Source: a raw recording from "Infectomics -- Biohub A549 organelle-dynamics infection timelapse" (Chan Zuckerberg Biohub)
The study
Live A549 human lung adenocarcinoma cells carrying a fluorescent organelle reporter are filmed over time on Mantis, a combined label-free and light-sheet microscope, uninfected or with Zika or dengue virus. The collection was made to follow organelle dynamics during infection; for this marker, 12 uninfected and 12 dengue fields are listed.

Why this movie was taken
It is one field of the dengue condition (MOI 5), not chosen for what it shows. Top panel: fluorescence, green = SEC61B (endoplasmic reticulum). The listed viral sensor (magenta) shows only background in this well, so no channel reports which cells are infected. Bottom panel: label-free phase of the same field, one plane. 50 frames, 26.6 min apart, from 3.5 to 25.24 h after infection, taking the archive's 'hours post perturbation' as the first frame; 0.182 µm per pixel. Fluorescence is a projection that may not span the whole cell depth, shown with gamma 0.7 and fixed contrast; the brightest parts can saturate. Bleaching, drift and focus are uncorrected. Fields of one well may overlap.

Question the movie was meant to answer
Do the distribution and brightness of the ER marker, and the shape and behaviour of the cells, change over this period after dengue virus addition, and if so, when and in which cells?

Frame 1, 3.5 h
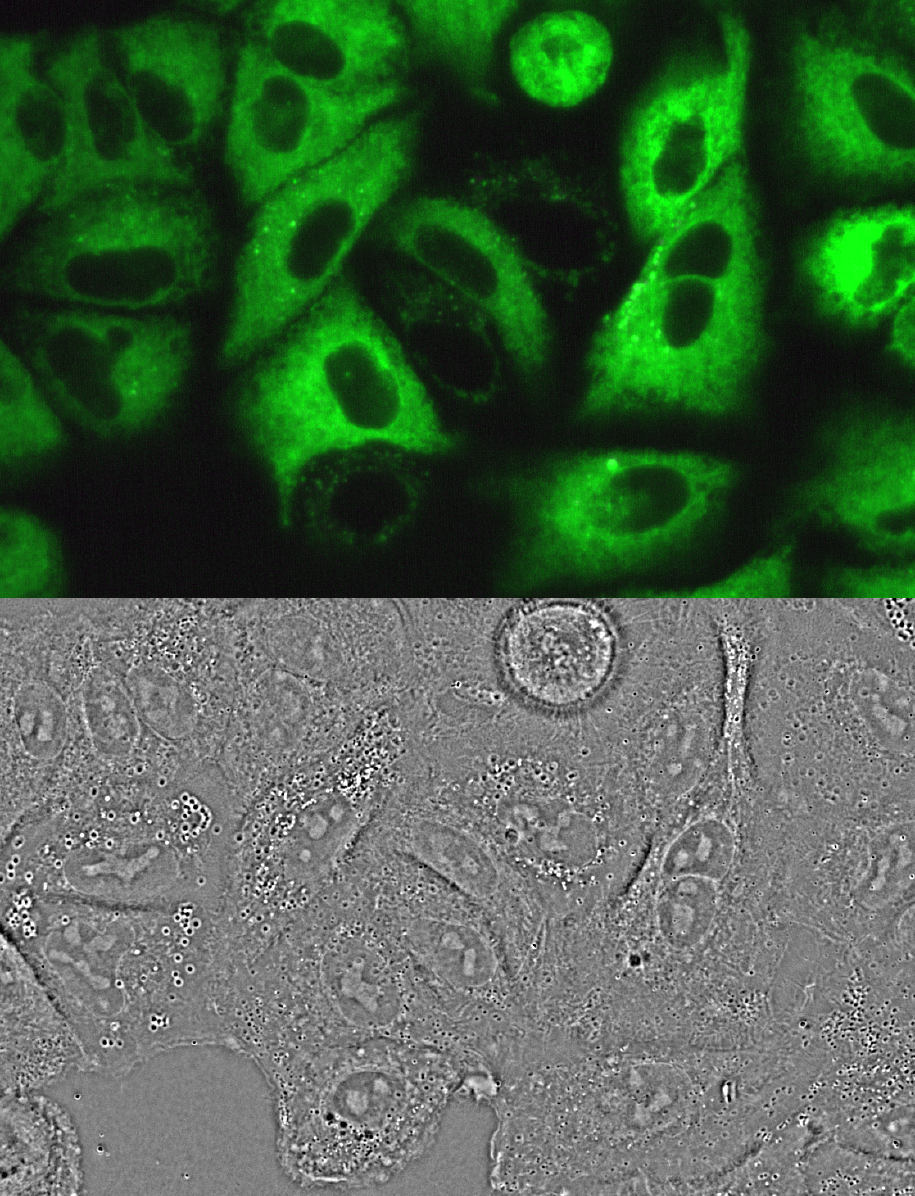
These A549 cells carry SEC61B, a subunit of the translocon through which new proteins enter the endoplasmic reticulum (ER), so the reporter marks ER membrane and the continuous outer nuclear envelope. Dengue depends on this organelle: its RNA is translated there into one polyprotein, and in other work viral proteins bend ER membrane into replication compartments, often near the nucleus. The movie asks whether ER distribution and cell behaviour change as that programme could unfold.

At 3.5 h, entry and first translation are probably under way, and large-scale remodelling would be early. Most cells look healthy: ER fills the cytoplasm, thins toward the edges and outlines smooth nuclei, while phase shows spread, nearly confluent cells with clear nucleoli and varying loads of granules, probably lipid droplets or lysosome-related vesicles. One cell holds two nuclei pressed together, each within its own envelope.

Reporter level differs widely. A few cells show only dim puncta, perhaps autofluorescence, yet have normal nuclei in phase, so low signal does not mean lost ER. One cell already has a very bright ER mass against an indented nucleus; this early, reporter overexpression is as plausible as infection. A rounded cell may be entering mitosis or detaching. These are baselines for judging later change.

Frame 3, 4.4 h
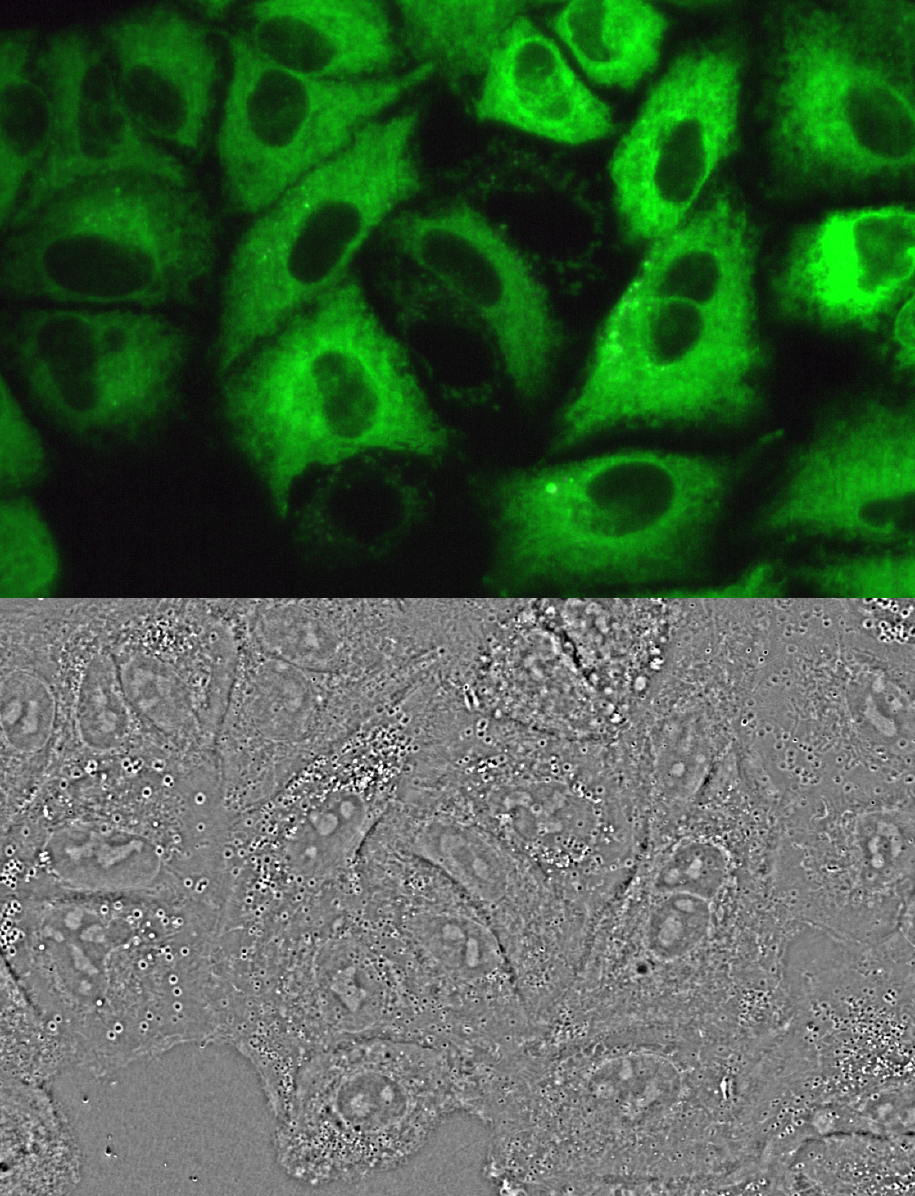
The rounded cell was in mitosis, which settles the earlier choice between division and detachment. By 3.9 h it has become two rounded daughters lying side by side, and by 4.4 h both have flattened and begun to re-adhere. Each now shows a SEC61B rim around a cleared nucleus, so ER membrane has re-enclosed the chromatin. Both daughters inherited strong reporter signal, as expected when the ER is partitioned between them. Their compact, bright look probably reflects incomplete spreading rather than viral ER expansion. One completed division shows only that this cell could still cycle, since its infection status is unknown.

The bright cell above the binucleate one draws in its long, narrow process, which has gone from phase by 4.4 h, an ordinary shape change for motile epithelial cells. The dense ER mass persists beside its indented nucleus, and the binucleate cell keeps its puncta. Elsewhere ER distribution holds steady, so no field-wide remodelling is visible yet.

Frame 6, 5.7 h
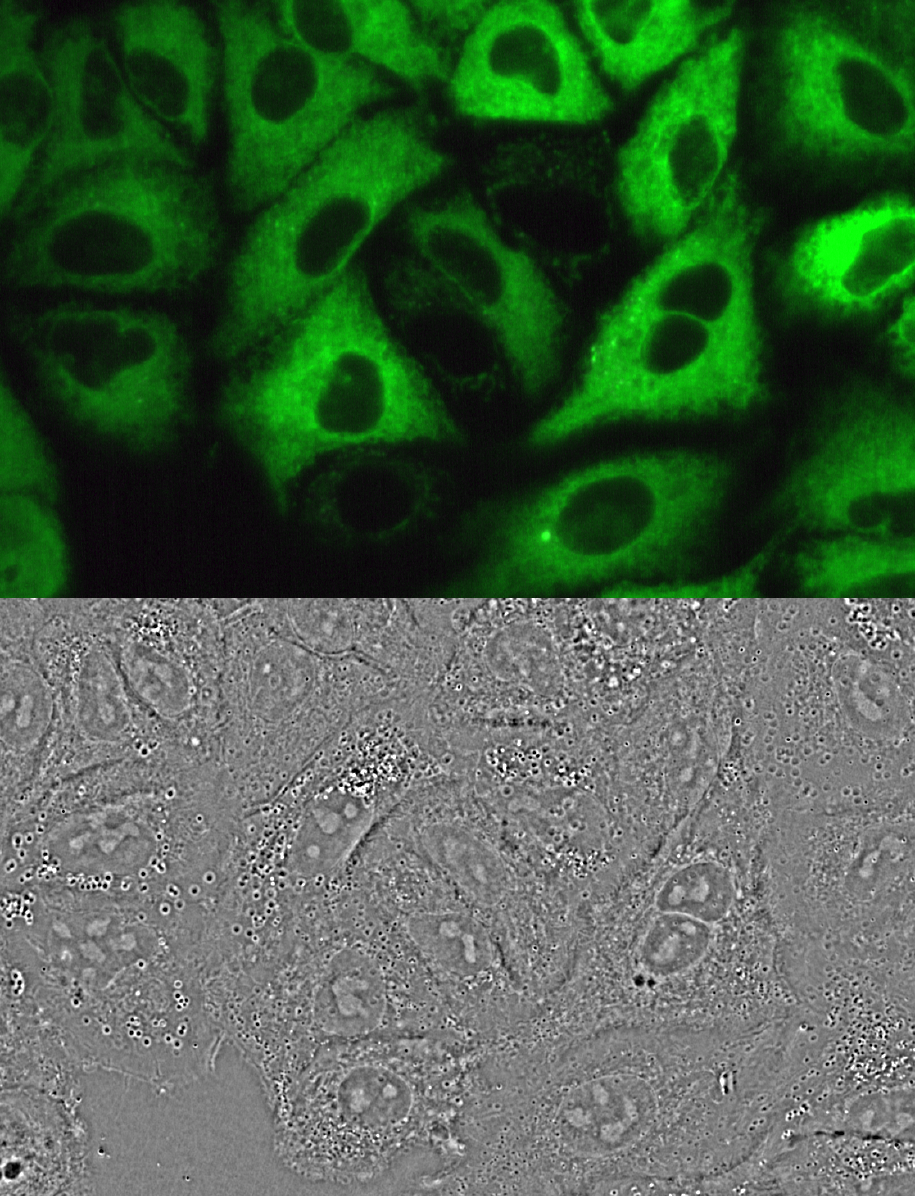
The two daughter cells are moving from mitotic exit into interphase shape, at different speeds. By 5.7 h the daughter nearer the middle of the field has flattened, its SEC61B-lined nucleus has grown from a compact form to a broad kidney shape, and phase now resolves that nucleus and nucleolus-like bodies within it. Nuclear import and chromatin decondensation probably drive the growth, while new adhesions spread the ER over a wider area. Its sister still has thick, granular cytoplasm in phase. This supports incomplete spreading as the reason for their earlier compact look.

The binucleate cell draws in slightly, then pushes out a tapered process that ER enters by 5.3–5.7 h, and cells bordering the open substrate advance into it, so motility continues. The bright ER mass persists, but its nucleus now looks less indented, perhaps because the cell has shifted or turned. ER elsewhere keeps its distribution; darker nuclear interiors may reflect focus, so no infection-linked remodelling is evident yet.

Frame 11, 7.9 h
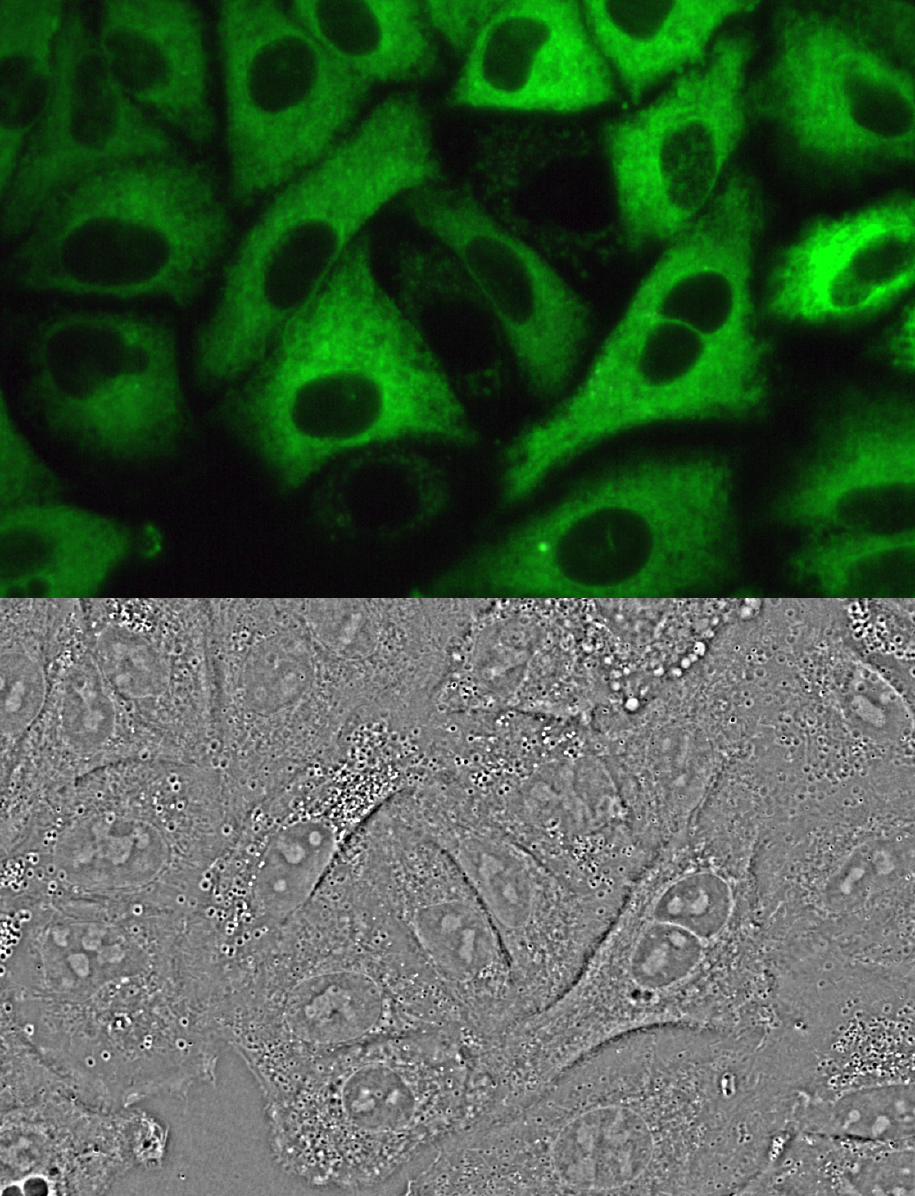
The cells keep migrating and rearranging their nuclei, and their ER networks stretch with them rather than collapsing around the nucleus. The binucleate cell lengthens and broadens its process until by 7.9 h ER fills it to the tip. Its two nuclei stay pressed together and its ER puncta become faint by about 7.0 h, so those were probably transient. In the triangular cell nearer the open substrate, the nucleus turns steadily from upright to crosswise, probably under cytoskeletal forces. The cell at the far side of that gap pushes in an ER-containing, ruffled front by 7.9 h.

In the cell below the binucleate one, a thin SEC61B line appears inside the nucleus at 7.5–7.9 h, most likely a nuclear-envelope fold, which uninfected cells also form. The slower daughter now has rounded, refractile beads along its border in phase, perhaps blebs, while its ER and nucleus look intact.

The dense ER mass looks less concentrated, though cell rotation, focus or bleaching could explain this. No remodelling is clearly attributable to dengue.

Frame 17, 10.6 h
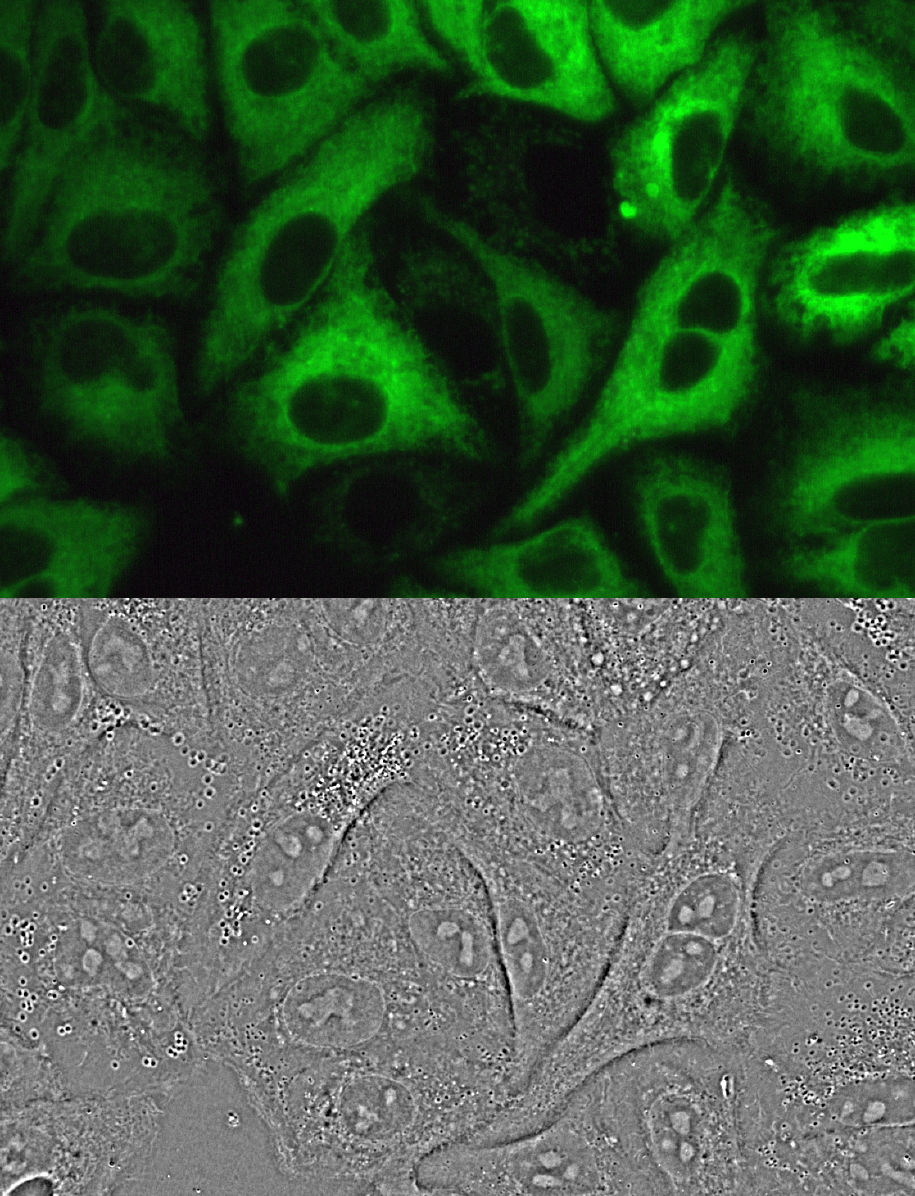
The cell below the binucleate one divides, so the ER changes there are mitotic. By 8.4 h its SEC61B nuclear outline has gone, as expected at envelope breakdown. By 8.8 h it is a sphere with ER around a cleared central bar, probably the metaphase chromosomes, and by 9.3 h two daughters have ER-rimmed, irregular nuclei. By 10.6 h they have spread and show nucleoli. The intranuclear line at 7.9 h may therefore have been a pre-mitotic envelope fold.

The bright cell above the binucleate one behaves differently. Its SEC61B concentrates at the cytoplasmic edge from about 9.3 h, then resolves into two compact bodies by 10.2 h, while its nucleus stays intact. Stacked ER, reporter aggregates or ER-derived autophagic bodies are all possible; infection could contribute but cannot be shown.

In the very bright cell beside the binucleate one, ER now surrounds a smooth, elongated nucleus rather than massing on one side, favouring reorganisation or turning over progressive accumulation. The slower daughter's border beads have dwindled, consistent with transient blebs.

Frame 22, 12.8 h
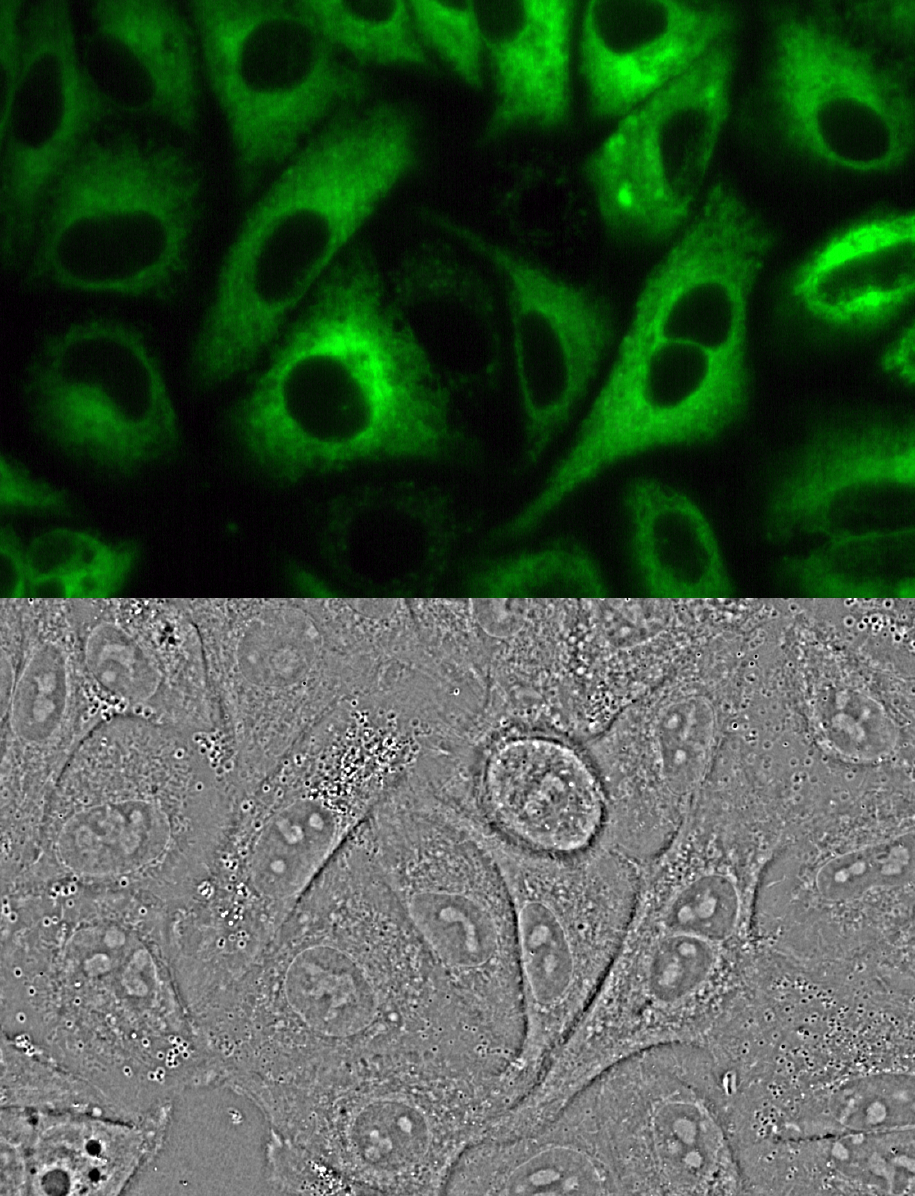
Two cells are gathering SEC61B-bearing ER beside the nucleus. In the triangular cell left of the binucleate one, ER is fairly even at 10.6 h, but by 11.9–12.4 h it forms a dense juxtanuclear crescent with small ER-poor gaps, while the nucleus goes from oval to rounder. The crescent persists at 12.8 h, though the gaps are less clear. In the large granular cell bordering the open substrate, ER that already sat in a nuclear bay becomes steadily denser. Dengue replication membranes concentrate near the nucleus in other work (PMC10754076), so both are candidate infection responses, but cytoskeletal repositioning or local cell thickening could also explain them.

A low-reporter cell beside the cell with compact bodies rounds up between 12.4 and 12.8 h, probably entering mitosis, although detachment remains possible. The cell at the far side of the open gap is spherical at 11.5 h, and by 11.9 h two bodies have parted, so it has probably divided, with its sister mostly out of view. The large vacuoles that SEC61B outlines as holes were already in this cell at 7.0–7.9 h, so it carried them through rounding; swollen endocytic compartments would fit.

The compact ER bodies do not multiply: one remains prominent, then dims at 12.8 h, arguing against steady accumulation.

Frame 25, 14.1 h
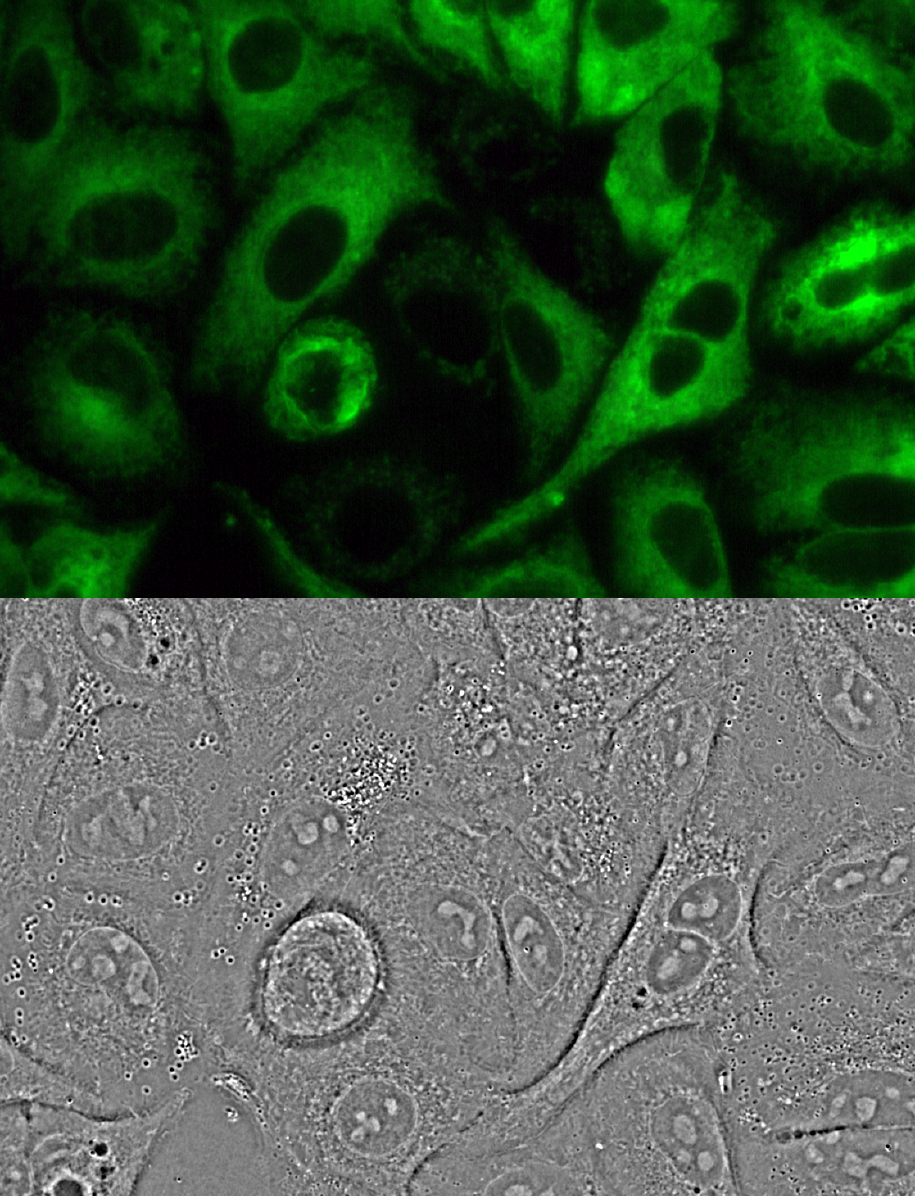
The triangular cell with the juxtanuclear ER crescent has rounded up, most likely to divide. Its SEC61B spreads round the whole nucleus by 13.7 h while part of the nuclear outline blurs. By 14.1 h the cell is a sphere with ER in curved, layered sheets around an irregular cleared centre, probably the chromosomes. Mitotic ER is commonly pushed outward this way. Entering division does not by itself explain the earlier crescent: five cells followed into mitosis in uninfected fields of this collection kept their ER without a comparably dense one-sided crescent. A viral cause therefore stays open, since an infected cell can still divide. Detachment remains possible until daughters appear.

The low-reporter cell did divide: two daughters separate by 13.3 h and flatten by 13.7–14.1 h, their granular cytoplasm still dim for SEC61B. In the neighbouring cell, the remaining compact ER body shrinks and is gone by 14.1 h, although ER stays dense along that edge, so the body was transient.

The large cell bordering the open substrate keeps concentrating ER beside its nucleus without rounding. The very bright cell beside the binucleate one now has a pinched nuclear outline and small ER-free holes at its margin. Folding and vacuoles could explain this; infection is unproven.

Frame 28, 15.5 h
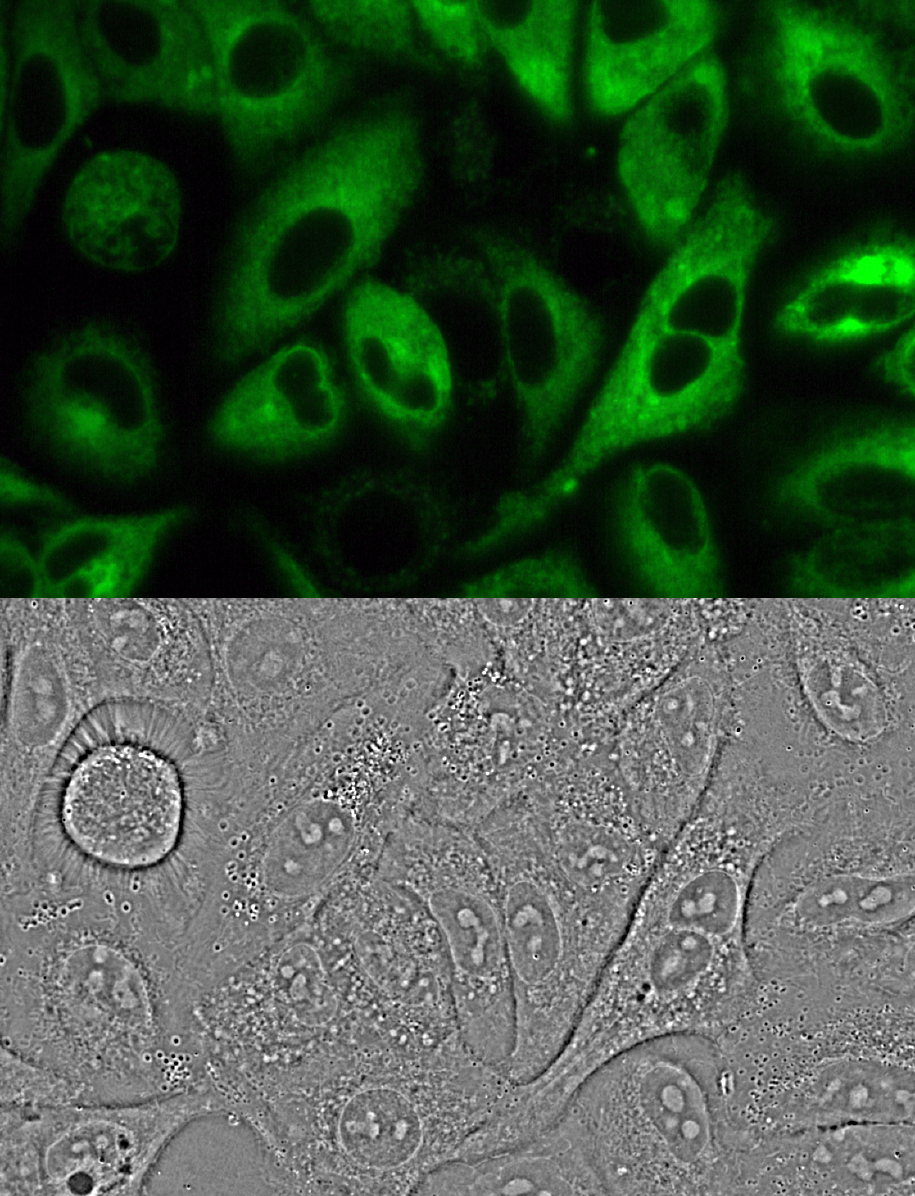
The triangular cell completed division, confirming that its earlier juxtanuclear ER crescent preceded mitosis and ruling out detachment. By 14.6 h, two daughters are separate, each with SEC61B around a cleared nucleus. The daughter nearer the open substrate masses ER beside its nucleus at 15.0 h, but this patch has largely faded by 15.5 h. By then both have spread, their ER is more even, and phase shows nucleolus-like bodies. Their nuclei are larger but notched or folded, probably because the envelope is still expanding and smoothing after reassembly.

A broad cell near the open side of the sheet, still flat with a smooth oval nucleus at 15.0 h, is a sphere by 15.5 h. Its nuclear outline is gone, patchy ER fills the sphere, and radial retraction fibres hold it to its former footprint. This strongly suggests mitotic rounding, though daughters are needed for proof.

The large cell bordering the open substrate has its densest juxtanuclear ER so far at about 15.0 h, while still flat. In the very bright cell beside the binucleate one, ER gathers into dense patches flanking an elongated nucleus. Infection is possible, but the earlier reversals favour reorganisation or turning over steady accumulation.

